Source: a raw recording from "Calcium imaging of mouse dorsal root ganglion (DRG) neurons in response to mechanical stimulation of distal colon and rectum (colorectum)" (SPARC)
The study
Colorectum, spinal nerves and T12 to S1 DRGs from VGLUT2-Cre x GCaMP6f mice are kept connected ex vivo in warm Krebs solution. The collection was made to characterize how colorectal afferents respond to mechanical (distension, mucosal shear) and chemical stimuli, and where they lie.

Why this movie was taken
One of many recordings; L6 DRG, male mouse 20200108, 14.5 weeks, saline group. The file name indicates mucosal shear (fluid flow along the colorectal lining); onset is not recorded. "lyr1" probably means a focal layer (unsure). Top: widefield GCaMP6f, brighter when calcium rises, reduced in size. Bottom: same field aligned, each spot's rise over baseline relative to its surroundings (black none, white 4%), lightly smoothed in space and time; it hides field-wide changes, and focus shifts, movement or debris can light it up. Rings or crescents there during tissue shifts are probably dust. 172 frames, 0 to 39.9 s, one kept in 14 of 2400, so brief events can be missed. Scale not recorded; the record's pixel size and frame rate do not fit this file. Few DRG neurons serve the colon.

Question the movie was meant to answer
Do any L6 neurons change calcium during the recording with mucosal shear, and if so where and when?

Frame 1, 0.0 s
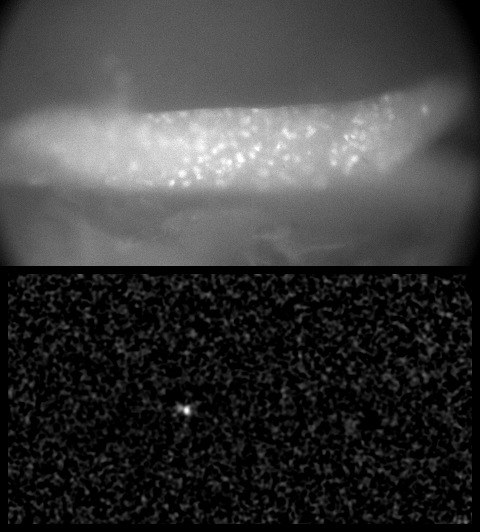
The L6 dorsal root ganglion holds the cell bodies of sensory neurons, whose single axon splits into a branch to peripheral targets and a branch to the spinal cord. Here the ganglion still connects through its nerve to the colorectum, so flow over the lining could open mechanosensitive channels in afferent endings and send spikes toward the cord. Spikes that invade the soma open voltage-gated calcium channels, and GCaMP6f, expressed through VGLUT2-Cre in most glutamatergic sensory neurons, brightens for a fraction of a second or longer.

Round somata cluster in the ganglion's middle and toward one end, while the paler, blurred opposite end probably contains mostly axons or lies out of focus. Their steady brightness mixes indicator level, resting calcium and depth, so a bright soma is not necessarily firing.

Most of the ganglion is quiet relative to baseline, but one compact spot within the soma-bearing region, toward its blurred end, is already raised. It is probably a neuron with elevated calcium, either firing now or recovering from earlier spikes. Because shear onset is unknown, this could be spontaneous activity or a response already under way, and many L6 neurons serve targets other than the colon. Whether the signal decays and recurs in place will help separate a neuron from drifting debris.

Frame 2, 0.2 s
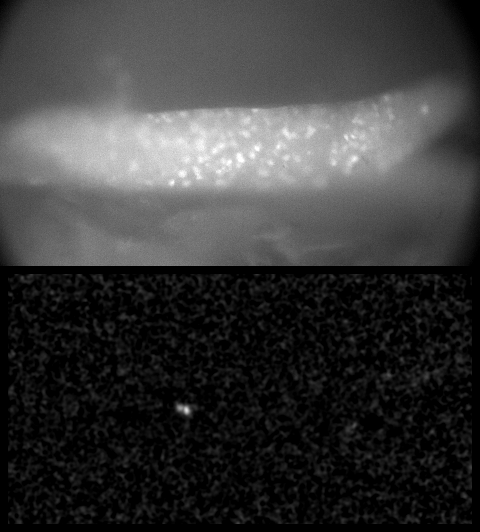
The raised calcium is holding in place over this fifth of a second, as expected if a neuron is still firing or clearing calcium slowly. GCaMP6f itself typically takes a few tenths of a second or more to dim after a spike burst, so persistence this short cannot separate the two. The signal now resolves into two touching lobes, the weaker one, already faintly present before, having gained on its neighbour. That could be two adjacent somata, with the second becoming more active, or one soma whose edges respond unevenly, for instance through a slight tissue shift.

The other somata show no clear rise. A faint patch in the cluster at the sharper end was already hinted at and stays close to the background flicker, so I would not call it a response. The general drop in that flicker probably reflects the time-smoothing at the recording's start, not quieter neurons.

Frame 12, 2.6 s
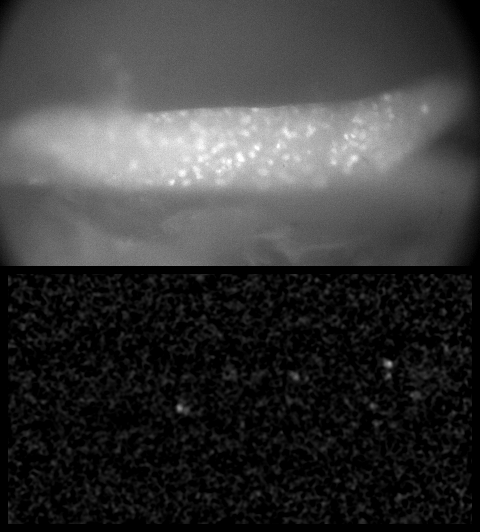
The active site near the blurred end nearly clears its calcium and then raises it again. The signal falls over about 1.4 s to a faint remnant, then climbs at the same place from 1.9 s and persists. A decline of that length suits a spike burst that tapers off, and recurrence in place argues against drifting debris. The lobe that was weaker is now the stronger, which favours two neighbouring neurons with separate activity.

Between 2.1 and 2.6 s other neurons may be joining in. Weaker spots appear at the sharper end, at mid-ganglion and near the upper edge, where the brightest lies on a visible soma with a fainter spot beside it. These rises follow an abrupt jump of the whole ganglion at 1.9 s, by less than a tenth of a soma's width. Displacement alone explains them poorly, because other resolved somata do not brighten. In a recording of this same field with probable graded distension, similar jumps accompany step-like responses, so this one may mark flow reaching the gut and tugging the nerve, though that is a guess. I would call the new spots candidates until they follow a calcium-like rise and decay.

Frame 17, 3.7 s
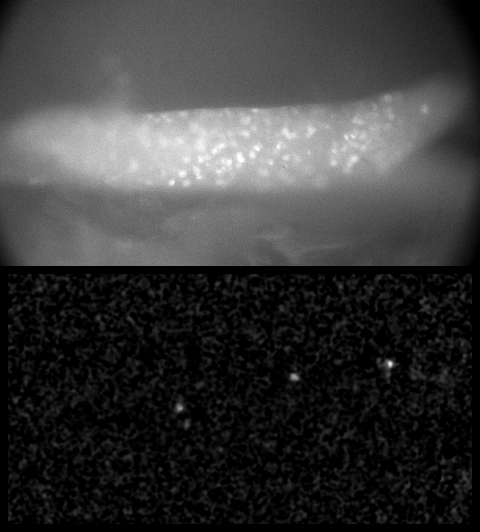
Three well-separated sites in the ganglion now hold raised calcium, each on its own schedule, which favours separate neurons. The soma at the upper edge near the sharper end climbs fastest, over about 0.7 s to its brightest level by 3.0 s, and is only slightly lower at 3.7 s. A mid-ganglion site, also close to the upper edge, builds more slowly to about 3.3–3.5 s and then eases slightly. The site near the blurred end stays raised throughout, and a weak spot appears just deeper than it at 3.7 s.

The ganglion moves back at 3.3–3.5 s, yet all three sites remain raised with the tissue returned, so displacement cannot be what lights them. GCaMP6f should dim within about a second of a brief burst, so these signals probably reflect continued spiking. Colorectal afferents responding to flow could do this, but so could ongoing spontaneous firing.

The weaker spots deeper in the sharper end fade as the tissue returns, which fits either short bursts or the passing shift. The fainter spot beside the upper-edge soma persists and could be a neighbour or scattered light.

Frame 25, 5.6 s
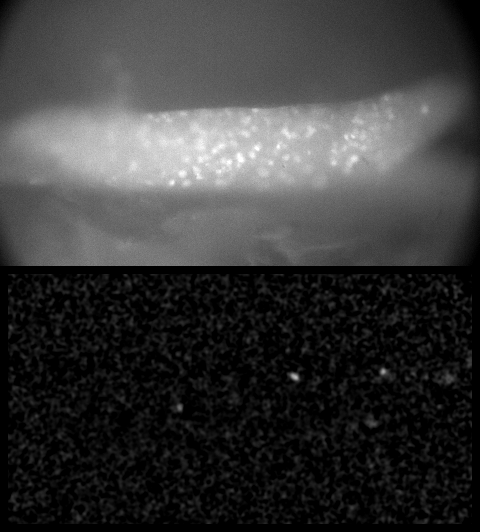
The active set of neurons is turning over rather than staying fixed. The mid-ganglion site strengthens by about 4.4 s and stays high, the clearest case for continued spiking, perhaps of a slowly adapting afferent, though a spontaneously firing cell would look the same.

The upper-edge soma loses its signal between 3.7 and 4.7 s, a decline quick enough for GCaMP6f once spiking stops, so its strong signal was a bout of only about a second. A spot just beside it, slightly deeper in the ganglion, rises as it falls, is clear by 5.4 s and is probably a neighbour taking its own turn. Closer to the tip, another spot comes and goes from about 4.0 to 4.9 s.

Near the blurred end, a second, deeper site peaks at 4.2 s beside the first and fades almost to flicker by 5.6 s. It is compact and lies on a small resolved soma, so it is probably a separate neuron firing a short burst, while the first site weakens but remains raised.

The ganglion lies nearly still through this interval, so the hand-over at the sharper end is unlikely to be movement. Faint patches at the tip and beside the sharper-end cluster at 5.4–5.6 s are only beginning and remain uncertain.

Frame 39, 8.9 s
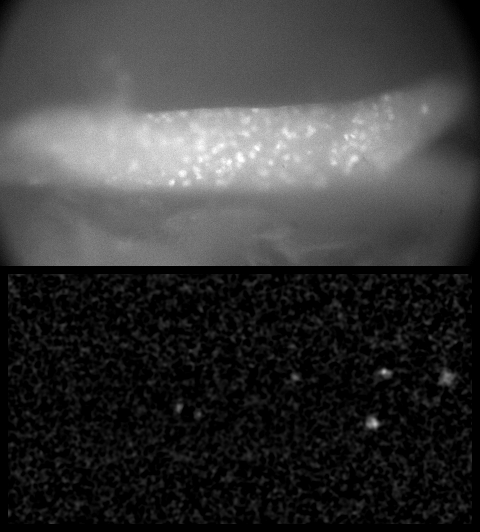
Activity in the ganglion keeps shifting between neurons. The mid-ganglion neuron's calcium declines slowly from its plateau, to about half by 7.7 s and to a faint signal by 8.4 s, then partly recovers by 8.9 s. GCaMP6f usually clears faster than that, so its firing probably tapered and resumed, as in an afferent under uneven drive or a spontaneously bursting cell.

Meanwhile, a site deeper in the sharper end, beside its soma cluster, emerges from about 5.1 s, climbs steeply from 7.0 to 8.4 s and holds. Accumulating spikes could produce this ramp. It lies beside rather than on a bright soma and is broader than the compact sites, as expected of a neuron below the focal plane. Sideways drift is an unlikely cause, since the ganglion barely moves and the tissue there is nearly even. The diffuse patch at the tapering tip strengthens after 8.4 s and could be another out-of-focus cell, but it is less certain.

The active site beside the upper-edge soma persists with a changing outline, consistent with neighbouring cells. Near the blurred end, the first site stays raised while a different spot beside it, on its sharper-end side, becomes clear by 8.4–8.9 s. The deeper neighbour stays silent.

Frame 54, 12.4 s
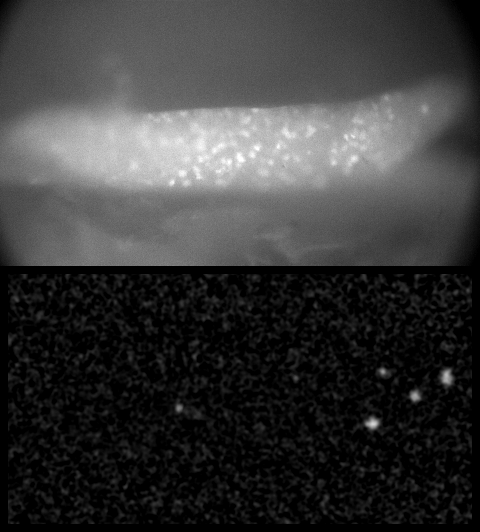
The sharper end of the ganglion now holds most of the activity, and a site there becomes active again. Between the soma cluster and the tip, where a brief rise had appeared around 3 s, calcium emerges from 10.3 s and climbs through 12.4 s. A neuron starting to fire repeatedly would ramp like this. No bright soma lies there at this focus, but in a recording of the same field with probable graded distension this position brightens at each step. It is therefore probably a colorectal afferent lying out of focus.

The deeper site beside the cluster has stayed high for about four seconds, so if neuronal it must keep spiking, as a slowly adapting afferent might. The tip patch has become more compact and brighter in place, making a neuron there more plausible. The ganglion stays nearly still, so drift explains these plateaus poorly.

The mid-ganglion neuron's renewed signal holds to about 10.3 s, then eases to a faint level by 11.7–12.4 s. The neighbour of the upper-edge soma keeps much the level it reached earlier. Near the blurred end, a third lobe re-emerges between the first site and the newer spot, making a row of three from about 10.5 s. It drops out at 11.9 s while the first site remains, consistent with separate intermittent firing.

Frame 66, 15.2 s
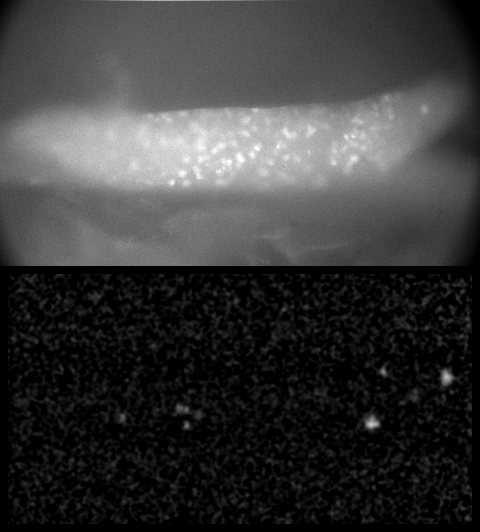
The mid-ganglion neuron fires another bout: its calcium returns in place by 12.8 s, holds to about 14.2 s, weakens from 14.5 s and is lost in the flicker by 15.2 s. A repeat after a dip supports a real, intermittently active cell and argues against simple adaptation to steady shear, though uneven flow could also re-excite an afferent.

The site between the cluster and the tip reverses its ramp after about 12.6 s, eases slightly to 14.2 s, then falls within about half a second to little above flicker. That last step is quick enough for GCaMP6f, so the neuron probably slowed and then stopped firing. The tip and deeper cluster sites stay high throughout. The ganglion holds its position, so sustained spiking is likelier than displacement.

Near the blurred end, the row of three rises together by 12.8 s, then weakens after 14.2 s. By 15.2 s the small soma just deeper than the row lights again exactly where it did at 4.2 s, so it is a recurrently active neuron. A spot closer to the blurred end emerges from about 14 s. Its position is also active in the probable distension recording of this field, which makes a neuron there plausible.

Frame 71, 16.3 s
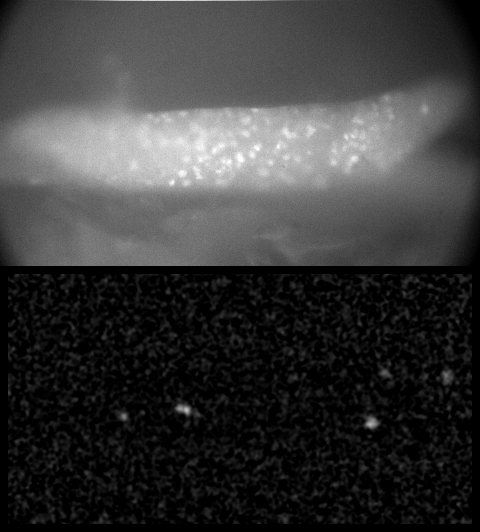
The two ends of the ganglion are diverging: the tip site dims while neurons near the blurred end become more active again. The tip site falls to about 60% of its level between 15.4 and 16.3 s and remains clearly visible. That pace suits spiking that slows rather than stops, and the ganglion does not move enough to explain it. The deeper cluster site stays high, so whatever sustains it is not shared with the tip.

Near the blurred end, the two touching lobes of the row brighten together from about 15.9 to 16.3 s. This could be renewed firing in adjacent neurons with shared drive, but one cell with two bright edges would also fit. The isolated spot closer to that end has persisted and become clearer, making a neuron there more plausible. The small soma just deeper than the row peaks at about 15 s and fades by 15.9 s, another burst of roughly a second.

The neighbour of the upper-edge soma falls almost to flicker by 15.9 s and weakly returns by 16.3 s, consistent with intermittent firing. The site between cluster and tip is now silent.

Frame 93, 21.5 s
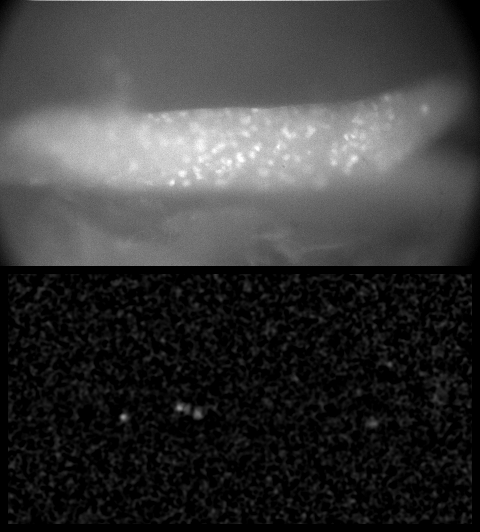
Activity is shifting back toward the blurred end as the sharper end quiets. The deeper cluster site stays high until about 18.9 s, then steps down to roughly half by 19.6 s and stays there through 21.5 s. Its firing probably slowed to a lower rate. The tip site partly recovers by 17.3–17.5 s, so its earlier fall was not final, but it is lost in the flicker by 19.8 s. The tissue hardly moves, so these losses fit weakening drive or adaptation better than displacement.

The upper-edge site resolves into two spots at 17.3 s. The one on the soma nearer the edge strengthens to 18.0 s, outlasts its neighbour and fades by 20.5 s, which supports two neurons firing separately. The mid-ganglion neuron has another modest bout, raised with fluctuations from about 16.6 to 19.8 s.

Near the blurred end, the member of the row on its sharper-end side strengthens from 19.4 s and peaks around 20.3 s, while the middle one weakens and the first holds. Their separate timing favours distinct neurons over a shared shift. The isolated spot persists, making a firing neuron there likelier.

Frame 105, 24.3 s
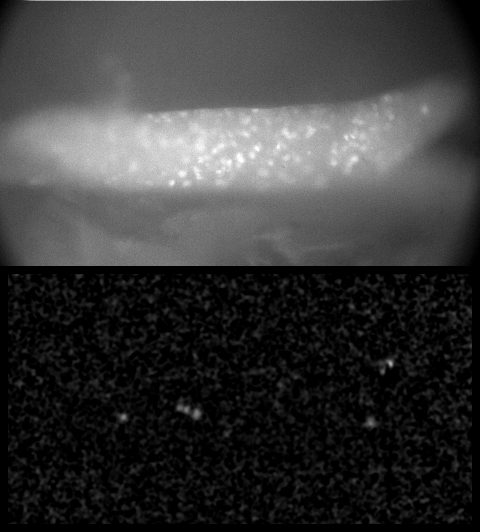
The sharper end of the ganglion falls silent, then several sites there become active again almost together. The upper-edge neuron fires a short bout, its calcium raised at 21.7–22.6 s and lost in the flicker by 23.3 s, a fall quick enough for GCaMP6f clearance. The deeper cluster site's remnant fades over the same interval. Between 23.8 and 24.3 s both return in place, with a weaker spot just deeper than the upper-edge one, the neighbour seen before.

This joint onset coincides with an abrupt jump of the whole ganglion, by less than a tenth of a soma's width and opposite in direction to the one at 1.9 s. Other resolved somata do not brighten with the jump, so displacement alone explains the signals poorly. A mechanical event at the gut could both tug the nerve and drive several afferents at once. In another shear recording of this ganglion the tissue also jumps at 23.8 s, so a change in flow, perhaps its end, is a plausible cause, though no flow record confirms it.

Near the blurred end, the isolated site and the row of three stay raised throughout, with only their relative strengths changing. Those cells were already firing and show no matching onset, so the joint response is confined to the sharper end so far.

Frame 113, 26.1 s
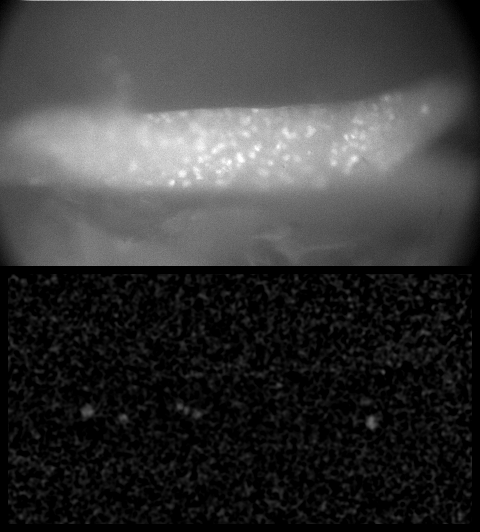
The sites that switched on together near the sharper end now part ways. The upper-edge neuron's calcium falls by 25.2 s, quick enough for GCaMP6f after a short burst. Its slightly deeper neighbour peaks as it falls, outlasts it and fades almost to flicker by 26.1 s, again as expected of two separate cells. The deeper cluster site instead strengthens and holds, so if neuronal it has resumed sustained firing. The tip site, active earlier for many seconds, returns weakly from 24.5 to 25.7 s, so at least four positions share this onset. The ganglion stays in its new position while the signals end at different times, which argues for firing and against a lasting displacement. Shared drive from the colorectum is plausible, with some afferents adapting faster than others.

Farther into the blurred end, a new site emerges at 25.4 s and grows through 26.1 s. It is about twice as broad as the focused cells, as a neuron deep to the focal plane would look, but no soma is resolved there. The isolated site beside it persists, while the row of three weakens after 25.4 s, as if its firing were slowing.

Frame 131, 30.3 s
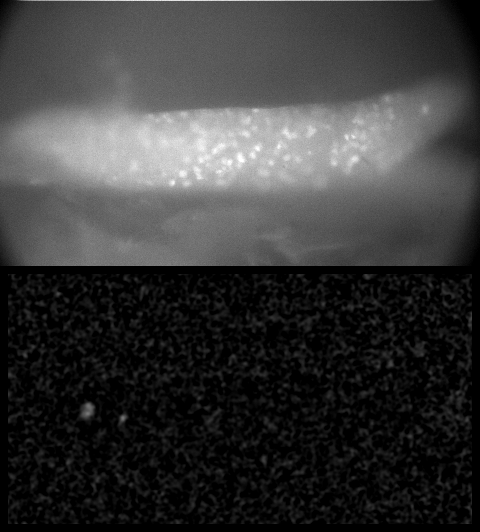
Activity in the ganglion narrows to two sites in the blurred end, as neurons elsewhere go quiet one after another. The deeper cluster site holds to 26.8 s, weakens by 27.5 s, is barely above flicker at 28.2–28.9 s and is then lost. If it is a neuron, its spiking probably wound down over about two seconds, since GCaMP6f usually clears sooner. The upper-edge neuron shows only a weak rise at 28.7–29.2 s, with another hint at 30.3 s.

The row of three separates further. The first member has faded by about 27 s and the one on its sharper-end side by 28.5 s, while the middle one stays raised to 29.4 s and is gone by 30.3 s. Such independent timing favours adjacent neurons over one moving soma.

The newest site, farthest into the blurred end, strengthens and stays high, while the isolated spot beside it persists. The whole ganglion slides sideways between 27.5 and 30 s, yet both sites keep their level. Sideways drift therefore explains them poorly, and sustained firing of out-of-focus neurons is likelier, although a slow depth change remains possible. The staggered losses resemble afferents adapting at different rates, but spontaneous bouts ending would look the same.

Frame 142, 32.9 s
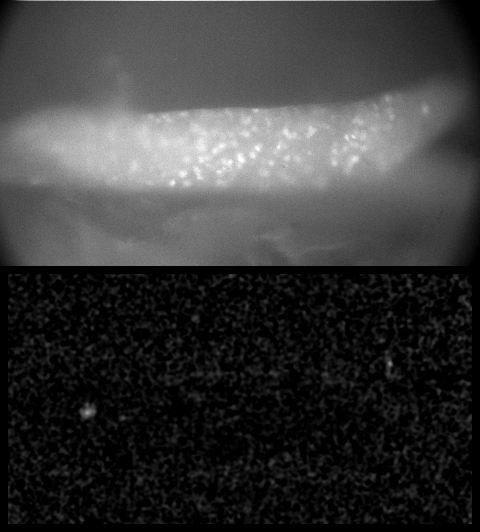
The upper-edge neuron near the sharper end starts another bout after several seconds with only a weak rise. Its calcium emerges clearly by 30.6–30.8 s at the position of a resolved soma, then stays raised with small fluctuations and is clearest around 32.4–32.7 s. About two seconds of signal outlasts what GCaMP6f should show after one brief burst, so the cell probably keeps spiking at a modest rate. Repeated returns to this soma make it one of the stronger cases for a real, intermittently active neuron, but such timing could be spontaneous as easily as driven by shear. A faint extension deeper into the ganglion at 31.3 and 32.9 s may be its neighbour, though it barely exceeds the flicker.

In the blurred end, the isolated site weakens from 30.6 s, reaches near flicker at about 32.4 s and partly returns by 32.9 s, while the farthest site stays high. Their parting argues against one shared focus shift behind both. The ganglion is steady after its slide, so the farthest site's plateau fits a continuously firing, out-of-focus neuron, though no soma is resolved there.

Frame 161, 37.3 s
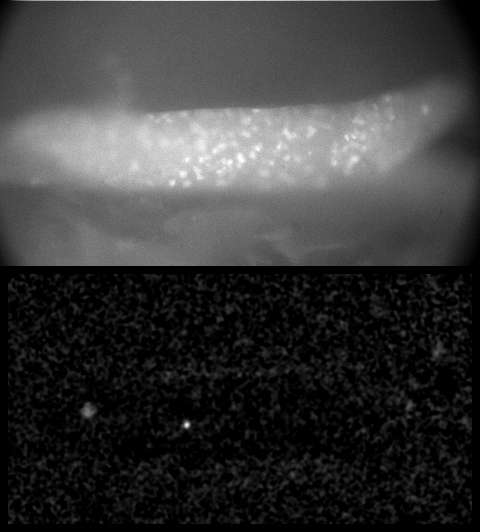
A neuron in the soma-bearing region, toward the blurred end, begins what is probably a spike burst. Its calcium emerges weakly from about 35.2 s, is clear by 35.9 s, strong by 36.6 s and still high at 37.3 s. The signal is compact and lies on a small, resolved soma, so this is one of the clearest events in the recording. It is the same soma, just deeper than the earlier row, that fired shorter bursts around 4 and 15 s. This third burst is its largest. A rise over roughly a second suggests repeated spikes, although time-smoothing stretches it. Late shear drive and spontaneous firing both remain possible, and three bursts at intervals of 11 and 22 s suit an intermittently active cell.

The upper-edge neuron's bout ends by 33.6 s, fast enough for GCaMP6f clearance. The isolated site flickers up weakly at 34.1–34.5 s, while the farthest site stays raised without a resolved soma. At the sharper end, two diffuse patches appear by 37.3 s. Neither sits on a clear soma or on an earlier active site, and the one at the tip borders a darkened area, which suggests local tissue movement more than firing.

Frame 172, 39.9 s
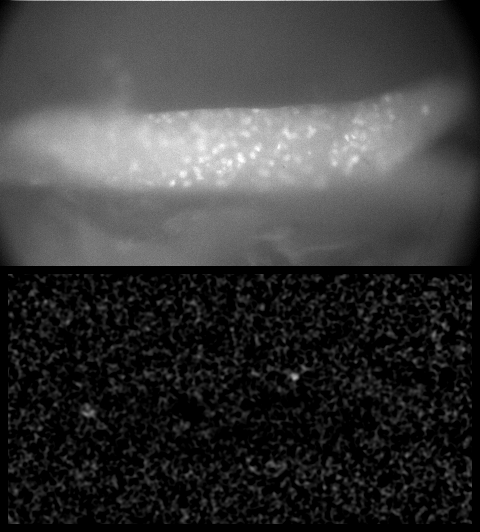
The compact neuron toward the blurred end completes its third calcium transient: its signal stays high to about 38.0 s, wanes from 38.3 s and is close to the flicker by 39.9 s. A rise over about a second and a smooth fall over roughly two, in place on a resolved soma, make this one of the most neuron-like events here. GCaMP6f should clear faster after one short burst, so spiking probably tapered.

The mid-ganglion neuron begins another bout: a signal at its earlier position emerges at 38.0–38.3 s and is clearest at 39.9 s, though reduced smoothing in the last frames may exaggerate the final rise. A faint band along that edge suggests slight movement there, so this return is less secure than the earlier ones. The farthest site weakens slightly without vanishing. The sharper-end patches are gone by 38 s, too brief and diffuse to call cells.

Overall, several L6 neurons change calcium at staggered times, most convincingly this one, the upper-edge soma and the mid-ganglion neuron. With no recorded shear onset, flow-evoked firing still cannot be separated cleanly from spontaneous firing.

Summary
The L6 ganglion holds sensory somata still connected to the colorectum. Spikes that invade a soma open calcium channels, and GCaMP6f reports the calcium rise. Most somata stayed near baseline, while about a dozen sites changed in place on separate schedules. The pair toward the blurred end was active from 0.0 s, dipped near 1.4 s, and formed part of a row of three that faded between about 27 and 30.3 s. The upper-edge soma was brightest at 3.0–3.7 s and fired again at about 16.5–20, 21.5–23, 24–25 and 30.5–33 s, partly alternating with its neighbour. The mid-ganglion neuron was raised from 2.3 s, with repeated bouts to about 20 s and a possible return from 38 s. A compact neuron toward the blurred end fired three times, peaking at 4.2, 15.2 and 37 s. Broader, longer signals appeared beside the sharper-end cluster (about 5–22 and 24–28 s), at the tip (5–19 s, briefly at 25 s) and farther into the blurred end (14–32 s and after 25.4 s). The ganglion itself jumped slightly at 1.9 s, moved back by 3.5 s, jumped at 24.0 s and slid sideways at 27.5–30 s. No ganglion-wide activation was visible, although the baseline map would hide one.

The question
Yes for calcium, only partly for shear. Several L6 neurons change calcium: the mid-ganglion neuron, the upper-edge soma and its neighbour, the row toward the blurred end and the compact neuron beside it. Return in place on separate schedules supports these, and so does the steadiness of the other resolved somata when the tissue moved. A recording of the same field with probable graded distension helps with identity. There the mid-ganglion neuron, two members of the row and the site between cluster and tip switch on and off together in steps of about five seconds, so these four are probably colorectal afferents. In related work, muscular-mucosal afferents respond to both distension and shear, while mucosal afferents answer shear alone (PMC6513768).

Timing is suggestive. Active area was smallest just before the jump at 1.9 s, peaked near 14 s and had fallen by 23 s, and several sites rose together at 24 s. Another shear recording of this ganglion jumps at 1.6 and 23.8 s, so these jumps may mark flow starting and stopping. That is an inference: the pair was active before the first jump, and activity in that other recording did not follow the same course. The movie therefore cannot prove that shear caused the firing.

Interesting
1. Four positions near the sharper end rose together as the ganglion jumped at 24 s, then ended at different times. If flow stopped then, this could be an off response to the mucosa relaxing. Displacement alone is unlikely because other somata did not brighten. A flow record and repeated on–off pulses, with the nerve blocked as a control, would decide.

2. Adjacent sites toward the blurred end (16.3 and 26.1 s) rise at overlapping times but fade separately. Neurons can be coupled through satellite glia, but dye coupling was absent in 3-month mice and appeared only from 8 months (PMC9916822), so it is unlikely in this 14.5-week animal. In the probable distension recording two members of the row begin at different steps, which favours separate afferents with different thresholds. Retrograde tracing and confocal imaging would test it.

3. Several signals last many seconds where no bright soma is resolved. They are up to twice as broad as the focused cells, and the two blurred-end ones kept their level through the sideways slide, so out-of-focus neurons are likelier than drift. The site between cluster and tip also answers distension, and a soma becomes visible close by at deeper focus. A focal stack with a calcium-insensitive second fluorophore would settle the rest.

